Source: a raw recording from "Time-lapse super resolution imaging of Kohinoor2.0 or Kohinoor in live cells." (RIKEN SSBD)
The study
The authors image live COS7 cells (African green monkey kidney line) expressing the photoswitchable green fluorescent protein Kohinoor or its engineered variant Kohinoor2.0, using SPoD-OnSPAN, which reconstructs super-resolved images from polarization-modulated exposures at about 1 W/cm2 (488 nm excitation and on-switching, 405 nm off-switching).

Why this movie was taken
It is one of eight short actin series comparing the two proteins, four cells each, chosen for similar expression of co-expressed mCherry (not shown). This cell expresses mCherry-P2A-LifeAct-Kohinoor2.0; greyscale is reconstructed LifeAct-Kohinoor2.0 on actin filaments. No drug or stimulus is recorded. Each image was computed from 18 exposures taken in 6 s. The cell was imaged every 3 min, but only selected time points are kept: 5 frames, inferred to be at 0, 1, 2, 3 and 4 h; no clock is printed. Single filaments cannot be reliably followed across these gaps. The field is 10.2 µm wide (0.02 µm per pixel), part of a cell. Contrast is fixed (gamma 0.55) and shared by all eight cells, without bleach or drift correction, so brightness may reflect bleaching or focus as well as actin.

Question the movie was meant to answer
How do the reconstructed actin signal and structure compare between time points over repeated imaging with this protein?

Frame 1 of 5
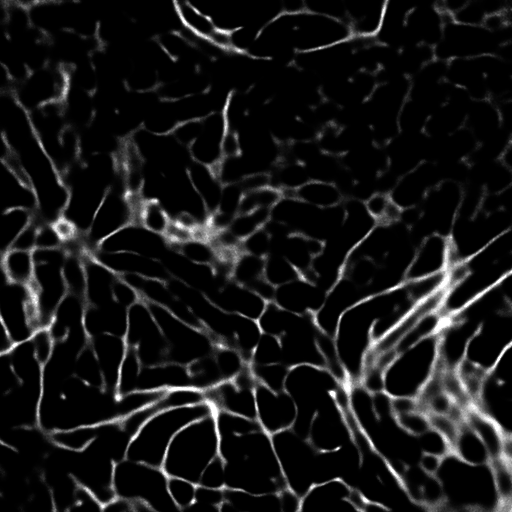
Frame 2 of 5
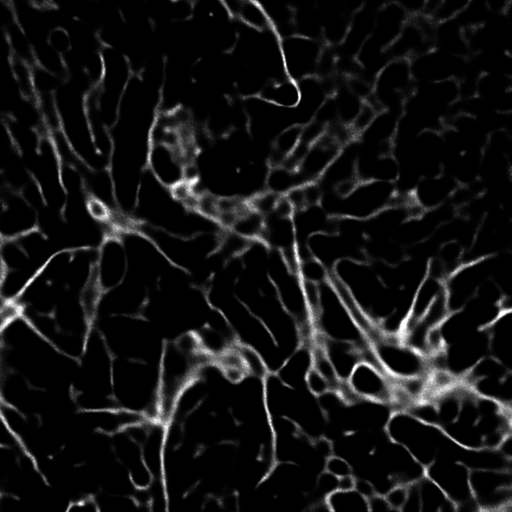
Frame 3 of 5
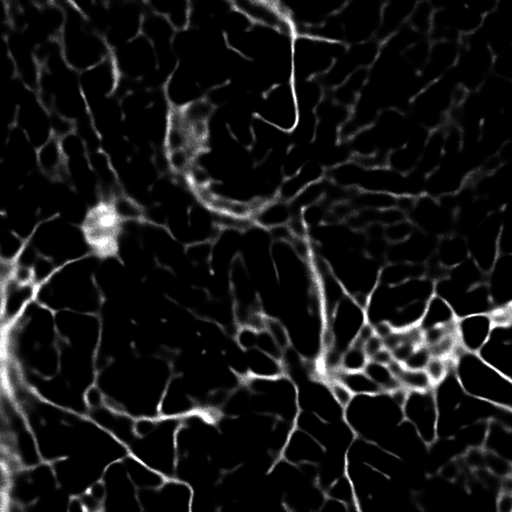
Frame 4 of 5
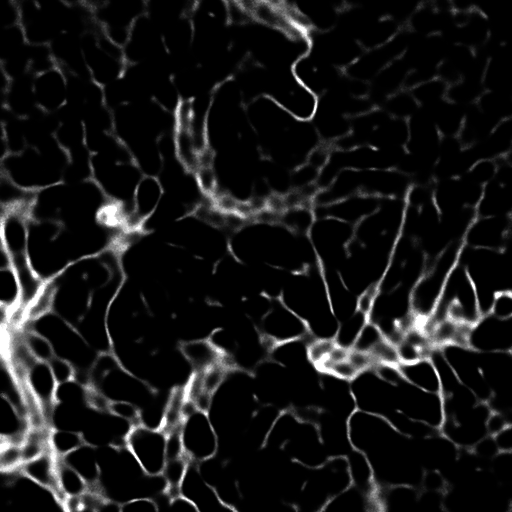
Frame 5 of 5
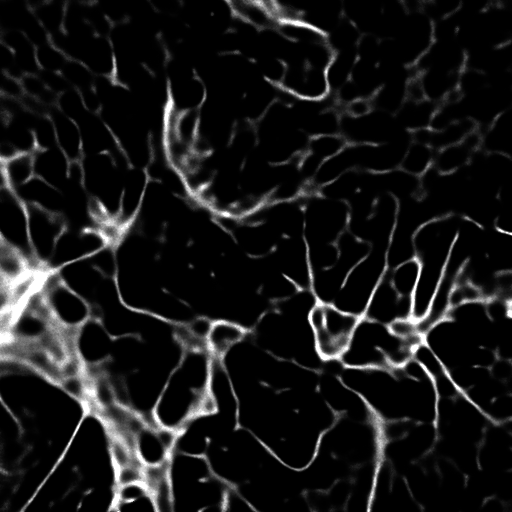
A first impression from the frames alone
One actin hub changes from ring to dense body to spiky star but stays tethered to the same neighbouring actin. The frames show a ring about 0.45 µm across beside a branching node (frames 1-2), a dense patch about 1 µm across (3), a smaller bright core with a tail (4) and a spiky star (5). A strand linking it to the bundle at the side of the field has counterparts in frames 2-5 and is straight in frame 5. Known from other work: Arp2/3-driven actin rings in HeLa cells convert to stars (PMC5316839), but quickly and without an hours-long anchor. Inference: this may be a long-lived organising site, such as an adhesion, podosome-like or membrane-bound site, whose internal architecture cycles between states. Hourly samples could instead catch unrelated short-lived structures that re-form at one site.

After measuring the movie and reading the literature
An actin knot keeps its place, changes shape
In one of six live monkey kidney cells, a micrometre-sized actin knot was found in about the same neighbourhood in all five images, inferred to be an hour apart, as a ring, a bright patch and then a spiky cluster, but the images cannot show that it is one continuous object.

The test that would settle this finding, following the hub through the authors' unselected 3-min frames, could not be run. What is seen is one hub in one of six cells, in five frames inferred to be an hour apart.

Actin structures in the cell cortex usually remodel within seconds to minutes. Here a ring about 0.5 um across in frames 1 and 2 is followed by a filled patch of about 1.1 x 0.7 um, a bright core with a tail, and a spiky cluster. The brightening in frame 3 is local, because the field mean hardly changes. Two corrections matter. The patch and core are clipped and keep internal dips, so 'dense' is partly a thick ring. And the hub has at least two parts, a ring or core and a branching node, 0.3-0.9 um apart; which one becomes the spiky cluster cannot be told.

Does the site persist? Its hub-masked neighbourhood matches from hour to hour at 0.63-0.80, against at most 0.48 for other cells. One uniform test, run on ten bright peaks in each movie, follows this hub through all frames and none of 50 peaks in the other five cells. But it does so only at a tolerance of 0.44 um, close to the hub's own size; tighter tolerances fail, as does whole-field registration, and the tolerance was chosen afterwards. A lasting site is likely; one continuous object is not shown.

The link to the left-hand bundle appears in 4 of 5 frames at 147-153 degrees and is straightest in frame 5. It is missing in frame 1, it shortens, and the bundle is remodelled. Random bright points are joined in about 70% of cases, so 'tether' goes beyond the evidence.

Each image is reconstructed from 18 exposures over 6 s, and contrast clips. This could sharpen a ring or fill a patch, but it does not explain a structure that moves with its surroundings.

The source paper uses these images to compare the two proteins and, in the passages read, discusses no hubs. The nearest known result is in HeLa cells, where 500 nm actin rings turn into stars quickly; shape-changing nodes are also known. Only following one site for hours is new, in a single example.

The best reading is ordinary actin turnover at a lasting junction. Re-formation by unrelated clusters remains close behind. Adhesion, podosome or membrane identity is untested.

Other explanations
1. Unrelated short-lived clusters near the same place, about 35%. For: hourly gaps; published nodes and vortices remodel within seconds to a minute; residuals up to 0.43 um; small bright-rimmed holes are common, 3-10 per frame. Against: position over four intervals and a steady link angle in four frames; 0 of 50 peaks in other cells do this.
2. One structure, or two stacked parts, at changing focal height, about 15%. For: no z-stack. Against: nearby arc and fine strands stay sharp, field brightness is steady, a Z-drift compensator is named; the caption's 'same focal depth' applies within columns.
3. Reconstruction or display making or filling rings, about 15%. For: each image is computed from 18 exposures over 6 s, so motion within 6 s is blended and sparse reconstruction can sharpen or hollow an object; contrast clips in frames 3-4; another movie has a fixed ring the record calls probably optical. Against: this ring moves with the cell. The raw averages of this cell were not available.
4. Podosome, adhesion or membrane-bound site: untestable with one channel.
These overlap and do not sum to 100%.

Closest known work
NEAREST: PMC5316839 (opened, passages): Lifeact in HeLa cells; actin vortices of 500 +/- 50 nm become asterisk-like stars and asters through Arp2/3. Same: ring size (0.4-0.6 um here), ring and spiky forms in a Lifeact-labelled cortex. Differs: change is fast, within seconds to a minute of recording, during adhesion; vortices free of interconnections; stars about 5 um. Left as new: one site followed over inferred hours, n = 1.
PMC5708734 (opened, passages): Lifeact in NRK and HeLa cells; clusters mostly under 0.6 um link filaments as nodes and change shape, merge and fork. Differs: movies of about 50-60 s, no hours-long site.
PMC8350982 (opened, passages): source, method paper.
PMC9678364 (abstract only): simulated actomyosin networks forming clusters or rings.
PMC5765046 (abstract opening only): podosome rosettes in Src-transformed fibroblasts.

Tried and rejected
Not runnable: 3-min frames, raw averages, z-stack, markers, drugs. Against the reading: whole-field registration gives no full hub chain; the uniform local test fails at 0.28 and 0.36 um; the upper-left test fails at 0.28 um; no repeat in 5 movies; no link in frame 1; connection no better than random bright pairs; two maxima with changing spacing, merging at heavier smoothing in frames 4-5. Rejected: global brightening as cause of the dense patch; rarity of the ring; cycling between states (no lost state returns). First automatic link tracing had misplaced ends and was redone. Four further searches gave no hours-long single-site case.

